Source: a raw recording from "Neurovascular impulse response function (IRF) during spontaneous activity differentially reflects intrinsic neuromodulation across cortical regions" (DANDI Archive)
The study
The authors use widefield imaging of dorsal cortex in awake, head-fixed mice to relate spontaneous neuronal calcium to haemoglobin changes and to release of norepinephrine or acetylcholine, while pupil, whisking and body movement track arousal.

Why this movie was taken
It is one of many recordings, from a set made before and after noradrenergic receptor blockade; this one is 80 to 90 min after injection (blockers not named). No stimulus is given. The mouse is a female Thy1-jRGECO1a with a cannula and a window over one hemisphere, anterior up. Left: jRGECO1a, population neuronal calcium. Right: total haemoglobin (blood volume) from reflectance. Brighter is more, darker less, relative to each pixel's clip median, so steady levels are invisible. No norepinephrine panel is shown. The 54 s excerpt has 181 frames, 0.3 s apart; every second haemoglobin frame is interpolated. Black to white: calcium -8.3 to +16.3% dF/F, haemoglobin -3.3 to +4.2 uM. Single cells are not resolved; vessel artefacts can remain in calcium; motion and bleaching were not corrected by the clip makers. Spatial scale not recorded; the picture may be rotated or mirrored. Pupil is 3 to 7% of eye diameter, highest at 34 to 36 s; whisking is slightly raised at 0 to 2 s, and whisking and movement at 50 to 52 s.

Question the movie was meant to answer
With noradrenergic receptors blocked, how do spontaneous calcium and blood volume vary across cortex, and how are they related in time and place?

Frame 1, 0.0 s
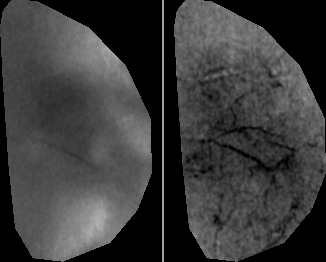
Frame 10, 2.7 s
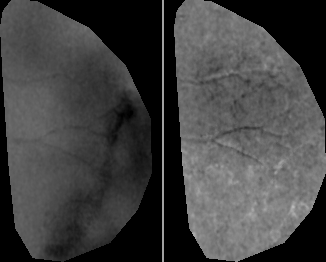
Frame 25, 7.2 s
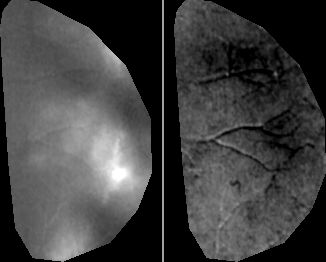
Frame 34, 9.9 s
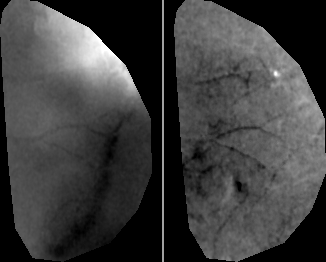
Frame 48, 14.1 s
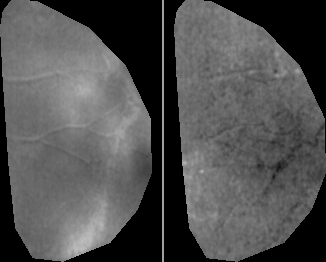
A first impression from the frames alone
Blood volume trails calcium by about 2.7 s after blockade, much later than before injection. Measured in the summary: the best delay is about 2.7 s here (mean correlation 0.48, or 0.42 after removing the field-wide average). It is about 0.9 s before injection in this mouse and another mouse, and 2.4 s and 3.3-3.9 s after injection. Published waking rest is about 1.2 s, and NREM sleep changes it by only a few hundred milliseconds (PMC7758068). Inference: losing noradrenergic constriction might remove a fast component that shortens and sharpens the vascular response, leaving slow recoil to set the timing. Low arousal, injection and time in the rig are confounds, and the recordings are short.

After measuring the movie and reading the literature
Blood volume responds slower after noradrenaline-receptor blockers
In all four recordings from two mice given noradrenaline-receptor blockers, local blood volume peaked about 2.5 to 4 s after nearby nerve-cell activity, against about 1 s in two recordings without blockers, but the cause is undecided because there was no dummy-injection control and the drugged mice were also still, with large slow brain activity.

What cannot be tested comes first. There is no vehicle clip, no sleep scoring and no absolute vessel size, so the cause of this effect is open. The one test of the first reader's mechanism that could be run went against its simplest form.

The measurement itself holds. Blood volume normally follows local nerve-cell activity by about a second. With the field mean removed, it lagged by 2.45-4.28 s in 4 of 4 blockade clips and by 0.93 and 0.98 s in 2 of 2 unblocked clips from the same two mice. Lags of 2 s or more were found in 786 of 829 well-correlated blocks after blockade and 13 of 363 without it. The response is also two to four times wider.

The claim applies to the local component. Without mean removal, the pre-injection clip peaks at -0.6 s and the resting clip's whole-field signal at 2.7 s, so a whole-field comparison would not show the change. At 0.06 Hz the resting clip (2.41 s) nearly meets the main clip (2.91 s). In mouse 302 an early but broad kernel fits almost as well.

Blocked cortex shows larger, slower calcium waves, which might move a correlation peak. They do not explain it: the gap persists within frequency bands, in deconvolved kernels and at matched event sizes, and unblocked kernels applied to blocked calcium give only 0.9-1.2 s. Median subtraction hides steady levels but cannot create a lag; interpolated frames do not matter. Six 54-s excerpts may not represent whole recordings.

The proposed mechanism was that noradrenergic constriction cuts the response short. In the one clip with a norepinephrine sensor, accounting for measured norepinephrine left the calcium kernel at 0.9 s. Planted slow kernels were recovered at 2.4-3.0 s in 10 of 10 settings, so the test could have seen it. Tonic constriction remains possible. Stillness alone is unlikely, since quiet bins of that clip also gave 0.9 s. Natural NREM sleep shifts the lag by only a few hundred milliseconds, but a drugged state may differ. Dilated vessels, lower blood pressure, injection and time in the rig all remain.

The nearest work I opened is a review reporting that in anaesthetised mice an alpha2 antagonist shortened and noradrenergic lesion prolonged hyperaemia. What is left as new is awake, spontaneous activity and a later peak. The source paper could not be read; its abstract says the response function depends on neuromodulation, and it may already plot this. I judge the effect real in these six clips, a new case of a known kind, with its mechanism undecided.

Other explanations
1. First reader's mechanism: noradrenergic constriction normally truncates the response. Needs a norepinephrine-conditioned kernel: run in the only clip with the sensor (796, one mouse, 54 s). Local calcium kernel stayed at 0.9 s, half-width 1.5 s. The test could have seen it: with a slow calcium kernel planted and a constricting norepinephrine kernel added (10 settings), the joint fit recovered 2.4-3.0 s every time, and constriction never made the calcium-only peak earlier than 2.7 s. So phasic linear truncation is unlikely; tonic or nonlinear constriction is untested. About 20%.
2. Sleep- or sedation-like state. For: large slow calcium, stillness, pupil median 6-8 vs 28 in 302. Against: natural NREM shifts lag only a few hundred ms; pupil does not order the lags (301: 16 vs 21, yet longest lag); but alpha blockade can change pupil itself (established knowledge). Needs EEG/EMG: cannot be run. About 25%.
3. Raised vessel calibre or lower blood pressure slowing dilation. Steady levels are subtracted: cannot be run. About 25%, overlapping with 1.
4. Injection, handling or time in the rig. Needs vehicle: cannot be run. About 20%.
5. Reduced movement alone. In 796 quiet bins the lag is 0.9 s (r 0.40), as in moving bins (0.9 s). Unlikely, one clip, quiet waking only.
6. Artefact: spectrum, event size, slow drift, interpolation, mean removal. A timing slip would shift rigidly; kernels broaden. Under 10%.

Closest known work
Nearest opened: PMC12516802 (review, passages), Table 1 citing Bekar, Wei and Nedergaard 2012: in anaesthetised mice atipamezole shortened and DSP-4 prolonged hyperaemia. Same: noradrenergic loss makes the response longer. Left as new: awake, spontaneous activity, receptor blockers, and a later peak as well as a longer response.
- PMC3519408 (Bekar 2012): tried, not in the collection; known only through the review.
- PMC7758068 (opened, passages): awake-rest lag 1.15-1.16 s; sleep differences a few hundred ms. Same measure; natural sleep, no drug.
- PMC5648115 (opened, passages): anaesthetised mice, GCaMP to oxyhaemoglobin offsets about 0.6-1.5 s; no noradrenergic blockers.
- PMC11785022 (opened, passages): discusses falling norepinephrine in NREM releasing vessels from constriction; no blockade kernel seen.
- PMC11177117 (opened, passages): related imaging system; no blockade data seen.

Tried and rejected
Rejected as causes: slower calcium spectrum; larger events; unrelated slow HbT plus interpolation, 0 of 40 simulations in each of two clips reaching 2.4 s; interpolated frames and choice of mean removal within blockade clips; a single stray episode; chance, by circular shifts and pixel shuffling; movement alone in 796; phasic linear norepinephrine truncation in 796, with a planted-kernel check.
Not used: cross-spectral phase above about 0.2 Hz (wraps); the sharply negative last lag of some FIR kernels; time reversal, which only flips the sign.
Could not be run: vehicle injection, EEG/EMG state, absolute vessel calibre, full 10-min recordings, sensor-conditioned kernels after blockade (no norepinephrine panel).

